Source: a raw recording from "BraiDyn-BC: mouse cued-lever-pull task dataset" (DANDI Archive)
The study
25 water-restricted, head-fixed mice trained over 15 sessions to pull a lever with the right forelimb within 1 s of a tone and hold it for water, while calcium activity was imaged across dorsal cortex. The collection relates cortex-wide activity to movement and behavioural change during learning.

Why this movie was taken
One of many sessions, not chosen for its content: training day 3, awake female VG1-GC#122 (VGluT1-Cre::Ai162, 158 days). GCaMP6s in excitatory neurons reports population activity through intact skull, not single cells. Left panel: blue-excited fluorescence, fixed contrast. Right panel: blue minus violet dF/F (brighter = more active; some blood-flow signal remains on vessels), against each pixel's 25th percentile in the clip, -8.6% (black) to +33.6% (white), 1 px smoothing. Olfactory bulbs top, visual cortex bottom, left hemisphere left. 199 frames, 0-59.4 s, about 0.3 s each (9 raw frames averaged), so faster events blur. Spatial scale not recorded. Tones (0.2 s) at 3.8, 34.7, 45.3 s, each followed by a successful pull; water at 4.7, 35.2, 45.5 s. Longest pulling bouts: 4.7-10.7, 35.2-41.8, 45.5-51.4 s, with licking at similar times; shorter bouts occur between. A load sensor recorded body movement.

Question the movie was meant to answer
Does activity across dorsal cortex change around tones, pulls, licking and water, and if so where and when, and what happens between trials?

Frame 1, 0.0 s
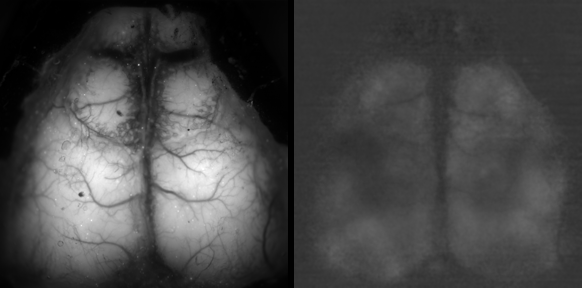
In this awake mouse, excitatory neurons across both hemispheres carry GCaMP6s, which brightens when spiking and synaptic input raise their calcium. Behind the olfactory bulbs lie frontal and motor cortex, then somatosensory cortex, with retrosplenial cortex beside the midline and visual cortex at the back. Surface veins and the midline sinus absorb light and appear as dark branches. Each patch pools many cells, probably weighted toward superficial layers and neuropil, and GCaMP6s decays slowly enough that brief bursts linger.

These areas are linked by thalamic and long-range cortical connections, including callosal fibres that often make the two hemispheres act together. The recording can test whether a tone, a right-forelimb pull (controlled mainly by left motor cortex), licking and water recruit them in sequence or broadly, and whether uncued movement does the same.

Now, 3.8 s before the first tone, the cortex is modestly and unevenly active. Activity is slightly raised in both frontal areas and in posterior and posterolateral cortex, while central somatosensory territory stays closer to its low reference. The mouse is not at rest: the recorded events put a brief uncued pull at 0.0-0.2 s and a lick contact at 0.1 s, so this may be the end of a movement state as well as shared ongoing activity or arousal. Low signal here means near each pixel's own low level, not silence.

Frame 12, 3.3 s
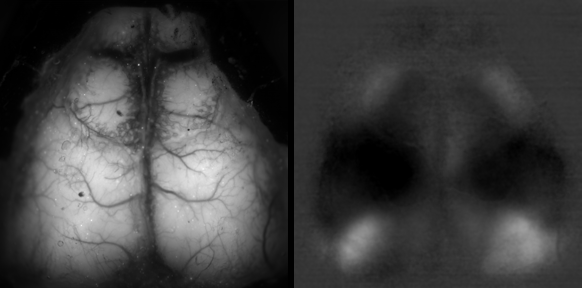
Cortex moves through several largely bilateral states before any tone, so ongoing activity alone can recruit large networks. At 0.6 s, paired patches in medial somatosensory cortex, probably limb or trunk areas, are active alongside left visual cortex; the olfactory bulbs brighten by 1.2 s, perhaps with sniffing. At 1.8 s much of dorsal cortex rises together, strongest in posterolateral somatosensory cortex, probably the whisker area, and in medial frontal cortex, and more on the left. No pull or lick is recorded between 0.2 s and the tone, so whisking or a postural movement is likelier than lever use. The midline vessels also glow and the widespread part fades within 0.3 s, so movement or blood-flow residue may contribute.

Somatosensory cortex then drops below its reference by 2.7 s, while visual areas, relatively low at 2.1 s, climb on both sides to a peak at 3.3 s, joined by frontolateral patches. This opposition suggests a network switch rather than uniform arousal, and it comes as the load sensor shows little body movement. The dark troughs may reflect reduced excitation, but imperfect haemodynamic correction could deepen them.

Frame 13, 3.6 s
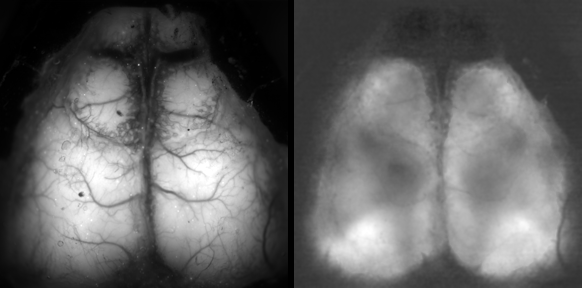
Excitatory activity rises across nearly the whole dorsal cortex of both hemispheres within one 0.3 s step. Frontal and motor cortex and the retrosplenial strips go from near reference, and lateral cortex from below it, to well above it, and the raw fluorescence brightens too. The earlier pattern persists beneath the rise: visual areas climb further, close to the top of the scale, while medial somatosensory cortex recovers from its trough but remains the least active region. A shared drive therefore seems to have been added to the existing state rather than replacing it.

The olfactory bulbs darken slightly and the midline sinus rises less than the cortex beside it, so a uniform change in illumination is unlikely, though some blood-flow residue could remain. Diffuse arousal input, such as noradrenaline or acetylcholine, could recruit cortex this broadly. A large body movement is a poor explanation, because the load sensor is far below its session average over 2-4 s and no pull or lick is recorded; small whisker or face movements remain possible. The tone comes at 3.8 s, so this averaged frame may include its onset, or the rise may precede it; the timing cannot establish an auditory response or anticipation.

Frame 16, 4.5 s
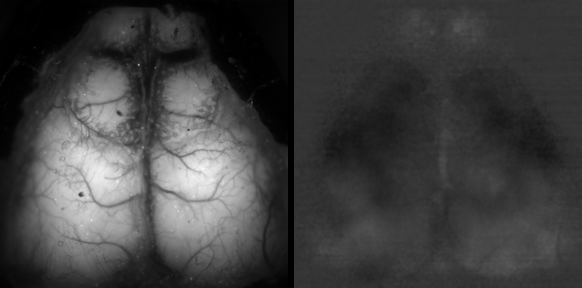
Cortical excitation collapses across both hemispheres after the tone instead of building toward the pull. The broad activation holds through 3.9 s, with visual cortex already easing, then falls close to reference by 4.2 s. By 4.5 s frontal, motor and anterolateral somatosensory cortex lie below reference on both sides, while posterior areas stay slightly raised. The olfactory bulbs brighten faintly, perhaps with sniffing.

A shared drive, possibly arousal or thalamic input, has probably been withdrawn, and local inhibition may deepen the frontal trough. The raw fluorescence dims too, but so large a drop within 0.3 s is fast for GCaMP6s decay, so movement or uncorrected blood signal may contribute; the midline sinus flares at 3.9 s.

The tone therefore falls near the crest of activity that was already rising, and adds no distinct auditory pattern. The successful pull should begin around now, yet left forelimb motor cortex shows no selective rise, although brief or deep firing could be missed. Water comes at 4.7 s, so this trough precedes reward.

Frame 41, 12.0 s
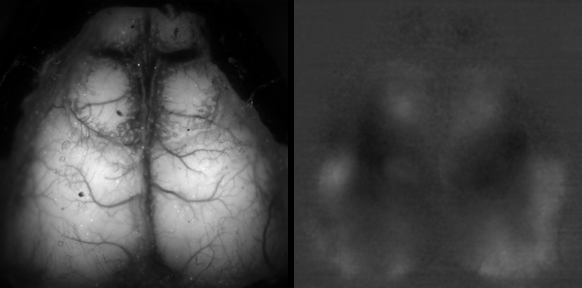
Once the mouse starts licking at 4.6 s and pulling at 4.7 s, excitation returns first along the frontolateral edge of both hemispheres. By 5.1-5.4 s a band runs from anterolateral frontal cortex, probably tongue and jaw motor cortex, back into the limb patches, around medial frontal cortex that stays lower. This is the best candidate for a lick-related response, since in other mice tongue-jaw motor cortex lies here and is needed for contralateral licking (PMC6859494). The band fades by about 6 s although licking continues.

Limb and trunk somatosensory cortex then dominates the bout, with anterolateral extensions, while visual cortex stays near reference. Limb feedback and bracing probably drive it, as the load sensor also rises. At 6.9 s the left side is much stronger, as right-forelimb use would predict; the right recovers by 8.4 s, so a bilateral postural contribution is likely. Persistence through 9.6 s suggests repeated drive rather than slow GCaMP6s decay. The bright midline vessel signal is not neuronal.

Around the bout's end the balance reverses: limb patches weaken as visual and lateral cortex rise, visual cortex peaking at 11.1 s. By 12.0 s limb territory is below reference, while frontal patches, left posterolateral somatosensory cortex (perhaps whisker area) and right posterior cortex remain active. Reduced input, local inhibition or residual blood signal could deepen that trough.

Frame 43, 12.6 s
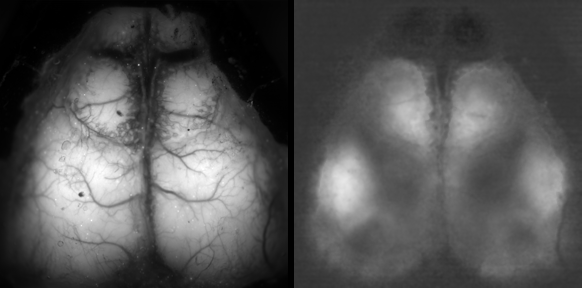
Between trials, with no tone or water, the cortex recruits what is probably its whisker sensorimotor network just before an uncued lever pull and lick. Posterolateral somatosensory cortex, probably barrel cortex, and medial frontal cortex, where whisker motor areas lie, strengthen together. The left posterolateral patch already leads at 12.0 s and expands by 12.3 s as the frontal patches sharpen; by 12.6 s both pairs are strongly active, with the right posterolateral patch catching up. In other mice, barrel cortex projects densely to whisker motor cortex (PMC5196025), and callosal input or two-sided whisking could align the hemispheres. The recorded pull and licks begin at 12.9 s, so the build-up could reflect preparation for that self-initiated action, whisking that accompanies it, or both; no whisker trace separates them.

The last step also adds a broad rise, perhaps arousal. Anterolateral cortex, deepest in its trough at 12.3 s, climbs above reference, while limb territory rises less and stays comparatively quiet. The state before this pull therefore looks unlike the limb-dominated bout that followed water. The darker olfactory bulbs and midline vessels make a uniform illumination change unlikely.

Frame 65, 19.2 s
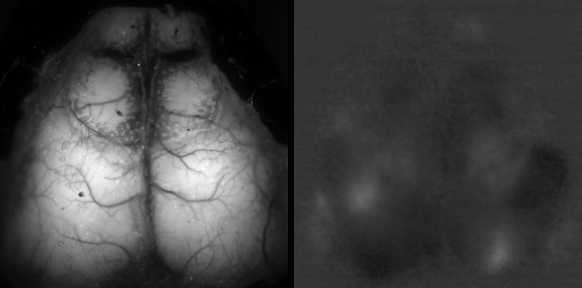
Without any tone or water, but with three uncued pulls and lick bouts, the cortex keeps switching between large networks, then settles into low, patchy activity. The whisker-network pattern is gone by 13.8 s, after the first pull, when posterolateral visual cortex leads and the olfactory bulbs brighten. By 14.7 s anterolateral somatosensory cortex has sunk deeply on both sides while visual areas stay raised. During the pull and licking at 15.2-16.0 s excitation becomes moderate and widespread, with a discrete left limb patch that fits use of the right forelimb.

At 17.1 s frontal, lateral and visual cortex are strongly active around quiet limb territory, which becomes the deepest trough as activity falls by 18.0 s. No pull or lick is recorded then, and this resembles the rise and collapse around the first tone, so that sequence need not have been tone-driven. Withdrawn arousal or thalamic drive is plausible, though residual blood signal may deepen the troughs.

The brief pull and licks at 18.3-18.6 s bring no broad burst, only a small right medial somatosensory focus at 18.6-18.9 s, on the side of the pulling limb. By 19.2 s only weak, unmatched foci stand out, in left posterolateral somatosensory and right visual cortex, probably because shared drive is now low.

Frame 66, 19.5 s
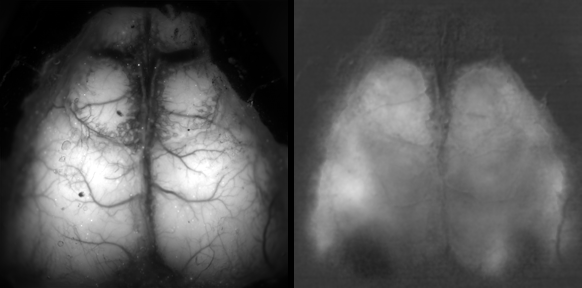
Excitatory activity returns across both hemispheres within one 0.3 s step, with no tone or water but as the mouse begins an uncued lick (19.4 s) and pull (19.6 s), ending the brief low state. The rise is uneven. Left posterolateral somatosensory cortex, probably barrel cortex near the earlier weak focus, becomes the strongest site, and activity extends forward along lateral cortex. Right lateral cortex reverses from a trough to clear activity, and frontal motor cortex rises on both sides, more on the left. Limb and midline territory gains less. This resembles the probable whisker sensorimotor pattern at 12.6 s, which also came at the start of a self-initiated pull, so preparation or execution of that action, with accompanying whisking and arousal, could drive it.

Visual cortex is only partly recruited: the right focus persists, while left visual and right posterolateral visual areas stay low. Broad drive therefore seems to amplify some existing local activity without engaging every area. The background just outside cortex brightens only slightly, too little to explain the rise.

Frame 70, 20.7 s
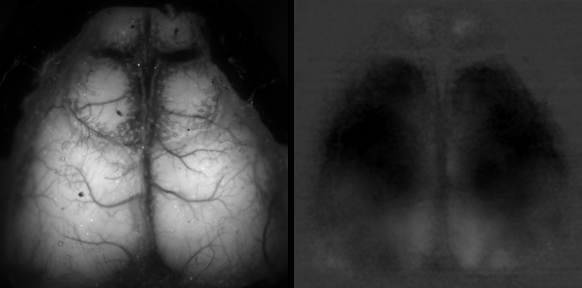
The excitatory network switches from a lateral sensorimotor state to a medial-posterior one as the uncued pull and licking end at 19.9 s. Broad activation holds, slightly weaker, through 19.8 s, then falls steeply by 20.1 s, leaving a fading left posterolateral somatosensory focus. Frontal and anterolateral somatosensory cortex sink below reference by 20.4 s and deepen on both sides by 20.7 s. Meanwhile retrosplenial and medial visual cortex largely keep their activity and recover slightly at 20.4 s, the left visual trough fills, and cortex beside the midline is largely spared. The olfactory bulbs brighten faintly, perhaps with sniffing.

The medial-posterior pattern thus stands out mainly because the rest falls away. Withdrawn arousal or thalamic drive plus local inhibition could produce this, as could the end of the movement. The trough is deepest in anterolateral cortex rather than at the strongest preceding focus, so simple local rebound seems insufficient, but its depth and speed leave room for residual blood signal. This rise and collapse needed no tone, but unlike the one at 17.1 s it accompanied a self-initiated action, so it does not show that such bursts are purely spontaneous.

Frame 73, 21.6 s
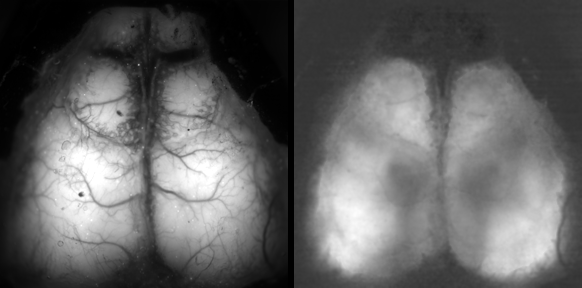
Cortex swings from its most widespread low state so far to one of its broadest activations, with no tone or water but at the start of another uncued pull (21.7 s). The trough first spreads, darkening anterolateral somatosensory and limb cortex further by 21.0 s and pulling retrosplenial and medial visual cortex down. Medial frontal cortex recovers first on both sides by 21.3 s, about 0.4 s before the pull, and excitation then surges across both hemispheres by 21.6 s.

The surge is strongest in posterolateral somatosensory and lateral visual cortex, with medial frontal cortex also strong, especially on the left. Limb territory climbs out of its trough but remains the least active part. The frontal lead may reflect preparation for the self-initiated pull, with whisking and arousal joining; the load sensor shows little overall body movement, so gross movement is an unlikely source.

Left posterolateral visual cortex was below reference just before becoming highly active, so the earlier idea that broad drive mainly amplifies existing activity does not hold here. Raw fluorescence brightens too, while the olfactory bulbs do not, supporting a mainly cortical rise.

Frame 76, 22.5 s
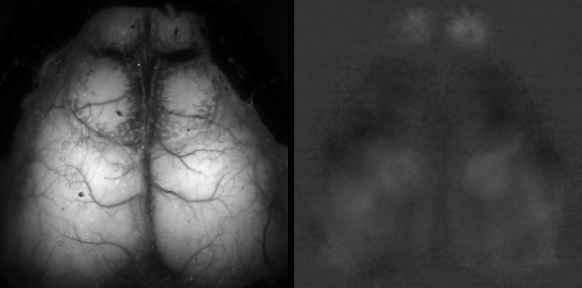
The cortex-wide burst ends as the uncued pull finishes at 22.0 s, and limb somatosensory cortex outlasts the rest. Broad activation weakens only slightly by 21.9 s, then drops steeply in most regions by 22.2 s. By 22.5 s frontal and anterolateral cortex lie below reference on both sides, and visual cortex is near it. Limb territory, the quietest part of the burst, falls less and is left as paired weak patches, with a small left posterolateral somatosensory focus, probably barrel cortex. The reversal therefore reflects loss of surrounding excitation more than new limb drive, although feedback from the pull or a postural adjustment could sustain these patches.

The olfactory bulbs brighten as cortex falls, as they did after the collapses at 4.5 and 20.7 s. This looks like a delayed rise, roughly 1 s after the cortical peak, rather than simple opposition; sniffing or a slow blood-related signal could cause it. The bursts at 17.1, 19.5 and 21.6 s are about 2 s apart, but the last two coincide with pulls, so repeated action is as good an explanation as a slow rhythm of shared arousal. The midline vessels brighten relative to falling cortex at 21.9 s, so blood signal or movement may exaggerate the fall.

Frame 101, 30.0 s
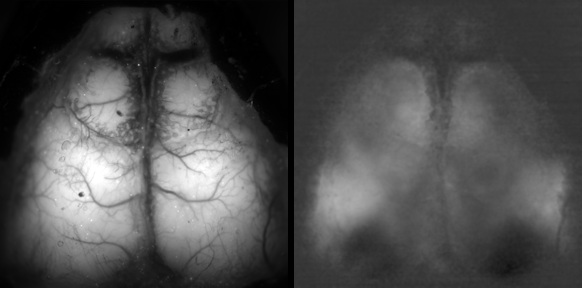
Between trials, excitatory cortex keeps rearranging which regions are active together, around two uncued pulls and one burst without any. By 23.7 s limb and lateral somatosensory cortex is in one of the deepest troughs so far, while frontal cortex is active on both sides. This frontal activity starts about 1 s before the pull and licking at 24.7-26.2 s, which suggests preparation; in other mice cortex-wide signals change seconds before self-initiated lever pulls (PMC9671502). Barrel cortex joins by 24.3 s and activity is broad by 24.9 s. During the pull, right anterolateral cortex leads, on the same side as the pulling limb, so orofacial or postural drive probably contributes. Limb and lateral somatosensory cortex, more on the right, remain active at 26.4 s.

Barrel cortex and paired visual foci lead another broad burst at 27.6-27.9 s, matching the next pull and lick, before frontal and somatosensory cortex sink by 28.8 s. From a very deep trough at 29.4 s, cortex then erupts at 29.7 s with no recorded pull or lick, strongest in left barrel and medial frontal cortex. At 30.0 s this is fading, with both visual areas below reference. Whisking could drive it without visual input; arousal alone would not explain such selectivity.

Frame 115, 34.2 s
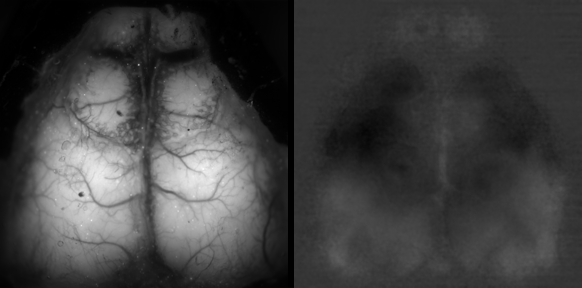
Before the second tone, excitatory cortex goes through three brief bursts. By 30.6 s the probable whisker network is embedded in broad activity, with visual cortex still lagging. Most cortex falls toward reference by 30.9 s, sparing barrel and medial frontal cortex, before a separate burst at 31.2-31.5 s in which posterolateral visual areas are strongest and limb territory relatively weak. That burst coincides with an uncued pull at 31.3 s, without licking, so the shift to visual cortex is not a simple spread of one event and may involve preparation or execution of the pull. The third burst, at 33.6 s, comes with no recorded pull or lick.

As at 22.5 s, limb patches outlast the collapse at 32.1 s, then fade by 32.7 s as frontal and anterolateral cortex sink. The olfactory bulbs begin to brighten during the 31.2-31.5 s burst, peak at 32.4 s and are nearly back to reference by 33.6 s. Their mitral and tufted cells, perhaps driven by sniffing, may therefore follow cortical bursts with a delay of about 1 s rather than oppose them, although breathing-related movement or blood signal could contribute.

By 34.2 s frontal, limb and especially left anterolateral cortex are low, while posterior cortex stays slightly raised. The midline vessel flare at 33.6 s means blood signal may exaggerate this fall. This frontal trough precedes the tone at 34.7 s, so neither tone nor pull caused it.

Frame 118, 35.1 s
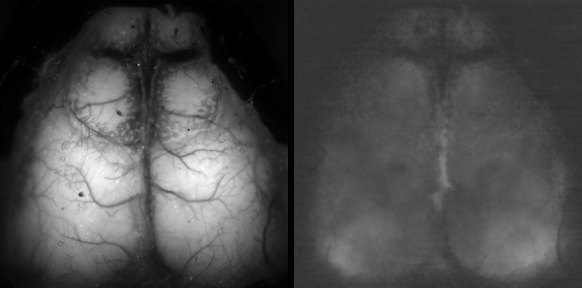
Excitatory activity jumps from the frontal trough to its strongest cortex-wide burst so far, then drains away as the second trial runs. Both hemispheres surge together by 34.5 s, strongest in posterolateral visual cortex; they weaken by 34.8 s and are only slightly raised by 35.1 s, with visual cortex last to fade. The olfactory bulbs lie near reference at the crest and rise over the next second, as after earlier bursts.

The first tone met a similar visually weighted crest, so a link to trial onset is now more plausible than the earlier notes allowed. However, the crest frame could include at most the tone's onset, and GCaMP6s rises slowly, so the burst probably began first. Spontaneous arousal, anticipation or preparatory movement could drive it; in other mice moderately loud tones also trigger whisking (PMC13326863), which could add to its later part.

Licking is recorded from 35.0 s and pulling from 35.2 s, during this decline, yet left forelimb motor cortex shows no selective rise. Unlike at 4.5 s, frontal cortex stays slightly raised just before water, so a deep trough is not required. The lingering midline flare is probably vascular.

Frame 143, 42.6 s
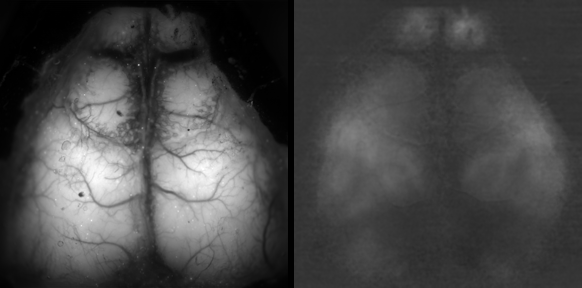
The sequence after water repeats. With licking from 35.0 s and pulling from 35.2 s, frontolateral cortex, probably tongue and jaw motor cortex, rises on both sides to a peak at 35.7 s while medial frontal cortex falls, as at 5.1 s. Limb and trunk somatosensory cortex then dominates: by 36.3 s it is strongly active, while medial frontal and posterolateral somatosensory cortex, parts of the probable whisker network, are low. This selectivity argues against arousal alone. The left patch is larger and already reaches anterolaterally, probably into forelimb cortex, and the right gains that extension by about 37 s. Right-forelimb feedback could explain the left bias, with bracing or postural movement recruiting both sides, in line with the raised load sensor. Both patches weaken at 39.0 s and recover by 40.2 s, which suggests renewed drive; the 39.0 s midline flare is probably vascular.

Near the bout's end, activity spreads into frontal and lateral cortex by 41.4 s, then limb patches fade as lateral somatosensory cortex, perhaps orofacial and whisker areas, leads at 42.6 s, just after pulling and licking stop. Visual cortex has not yet risen clearly, so the limb-to-visual switch seen after the first bout is still to come or absent. The olfactory bulbs brighten with active cortex at 41.4 and 42.6 s, so they do not simply oppose it.

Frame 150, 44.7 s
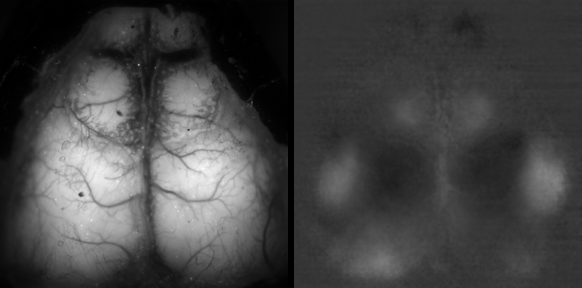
After the bout, excitation passes from limb and lateral somatosensory cortex to visual cortex, then to the probable whisker sensorimotor network. Left visual cortex rises by 43.2 s as the limb patches fade, and the right joins by 43.8 s, so the limb-to-visual switch seen after the first bout recurs.

Visual cortex then weakens, while medial frontal patches appear faintly at 43.8 s and sharpen by 44.7 s. Posterolateral somatosensory activity, already confined to paired foci, grows steadily on the right from 44.4 s, while the left dips at 44.4 s and strengthens again, which suggests renewed drive, perhaps from whisking. Limb territory sinks slightly below reference on both sides as these neighbours rise. Lost limb feedback or local inhibition could explain this, although the lingering midline glow leaves room for blood signal. The olfactory bulbs dim, perhaps as sniffing changes.

No pull or lick is recorded here and the load sensor is low, so this selective state develops in a mouse that is nearly still. It comes about 0.6 s before the third tone, and any broad crest at this tone has yet to appear.

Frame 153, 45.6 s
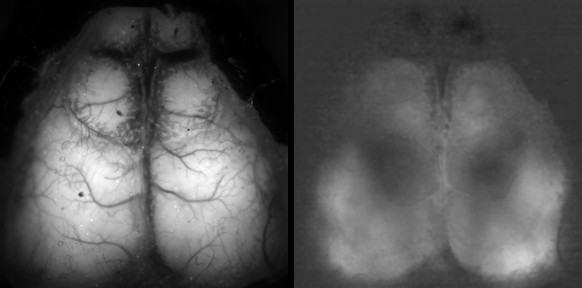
Probable whisker network activity swells before the third tone, then gives way to a broad, visually weighted crest like those that met the first two. By 45.0 s barrel cortex, now about twice as strong on the left, and medial frontal cortex intensify while visual cortex fades. Excitation then spreads through posterior cortex by 45.3 s, and right posterolateral visual cortex leads. The crest therefore recurs at all three tones, which favours a trial link, although a visually weighted burst also came at 31.2-31.5 s with an uncued pull. This averaged frame includes the tone, so a tone contribution is possible, yet the whisker-network build-up began earlier while the load sensor was low, perhaps with arousal or preparation.

Licking is recorded from 45.4 s and pulling from 45.5 s, while limb territory is still near or just below reference around a very active surround, again without a selective left forelimb rise. By 45.6 s, just after water, the surround weakens while limb territory begins to fill on both sides. Early limb feedback could do this, as could released inhibition or blood-signal residue, given the brighter midline vessel.

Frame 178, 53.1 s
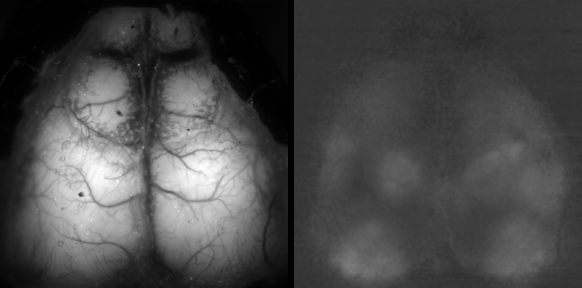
Limb and trunk somatosensory cortex takes over after water for the third time, so its recruitment during the pulling and licking bout is highly repeatable. A brief frontolateral rise, probably tongue and jaw motor cortex, is present at 45.9 s, about 0.4-0.5 s after water as in the other bouts, although here it overlaps the fading crest. By 46.8 s limb territory has become paired active patches, and the visually weighted crest is gone. The patches shrink by 48.0 s and strengthen again at 49.2 s, which suggests renewed drive from limb feedback or bracing, with raised body load. The left bias is smaller than in the first two bouts, and by 50.7 s the right side is brightest at its anterolateral end, probably forelimb cortex, while the left extends posterolaterally. Right-forelimb use alone would not predict this, so two-sided posture or left-limb movement probably contributes.

Limb activity fades by 51.9 s, just after the bout, as visual and lateral somatosensory cortex rise. The limb-to-visual switch has now followed all three bouts. At 53.1 s, a left limb patch and right anterolateral band return while visual cortex stays active. An uncued pull with licking is recorded from 52.6 s, so even a small movement brings limb activity back, and these networks can be active together.

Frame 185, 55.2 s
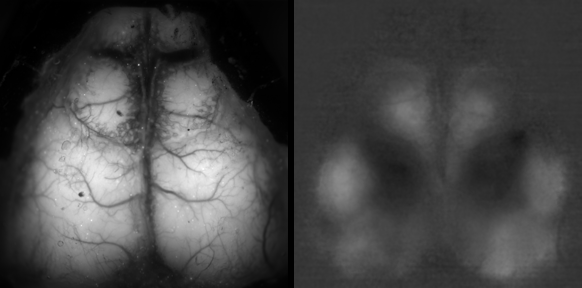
Cortex switches from a limb and lateral sensorimotor state to the probable whisker network once an uncued pull and licking end at 53.8 s. The left limb patch and right anterolateral band persist through 54.0 s while lateral cortex strengthens, led by left lateral somatosensory cortex, and the olfactory bulbs brighten. This fits the recorded forelimb and orofacial movement, perhaps with sniffing, although the right-hemisphere band is not what a right-limb pull alone predicts; the 53.7 s midline flare is probably vascular.

By 54.6 s that activity has gone and limb territory is near reference, with only weak frontal, barrel and visual foci left. Barrel and medial frontal cortex then strengthen together through 55.2 s, more on the left, and right visual cortex joins. No pull, lick, tone or water is recorded between 53.8 and 55.2 s. Limb territory sinks slightly below reference as they rise, so lost limb feedback may start the trough and local inhibition deepen it, although blood signal may contribute. The bulbs dim, as at 44.7 s.

This closely repeats the selective state before the third tone, this time outside a trial.

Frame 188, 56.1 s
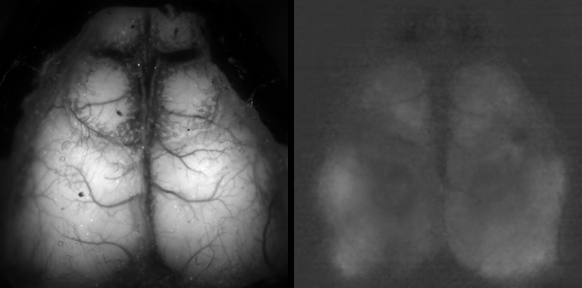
The probable whisker network ignites into another cortex-wide burst, with no tone or water but at the start of an uncued pull (55.6 s) and licking (55.7 s), and the burst drains within about 0.6 s. At 55.5 s barrel cortex, strongest on the left, medial frontal cortex and posterolateral visual cortex surge together. The whisker-to-broad sequence resembles the build-up to the third tone, so it needs no tone. Both times a pull and licking followed, so preparation or onset of the action, with whisking and shared arousal or thalamic drive, could explain both.

Limb territory is left out despite the pull: its trough shrinks to paired cores near reference at the peak. These cores fill only slightly by 56.1 s, ending slightly above reference as the surround falls, with weak barrel and visual activity remaining. Release from local inhibition fits this opposite movement, as could limb input or recovering blood signal.

Frontal cortex has not sunk below reference and the olfactory bulbs have not brightened by 56.1 s, only 0.6 s after the peak.

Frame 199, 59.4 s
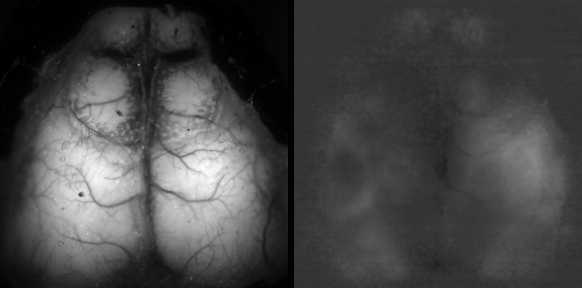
With no tone or water, cortex completes another collapse and whisker-like recovery, then becomes strikingly one-sided during an uncued pull. By 56.7 s right frontal cortex begins to sink below reference, the left following by 57.0-57.3 s, while the olfactory bulbs brighten about 1 s after the burst. Paired limb patches again outlast the surround, then fade as anterolateral cortex falls into a very deep bilateral trough by 57.6 s; residual blood signal may exaggerate it.

Medial frontal and barrel cortex recover together by 58.2 s around still-dark limb territory, just before a pull and licks at 58.3-58.7 s. By 58.8 s excitation is broader, but right frontal and lateral somatosensory cortex dominate, and the right lateral focus persists at 59.4 s as the left weakens. This is the hemisphere on the side of the pulling limb, so right-forelimb feedback cannot explain it; left-sided whisker, face or limb input might. Callosal links do not enforce symmetry.

Across the clip, frontolateral and then limb activation after water, and the later limb-to-visual switch, repeat in all three trials. Cortex-wide bursts also occur without tones, at seven of eleven uncued pulls and five times with neither tone nor pull, so tone-specific drive remains unproven.

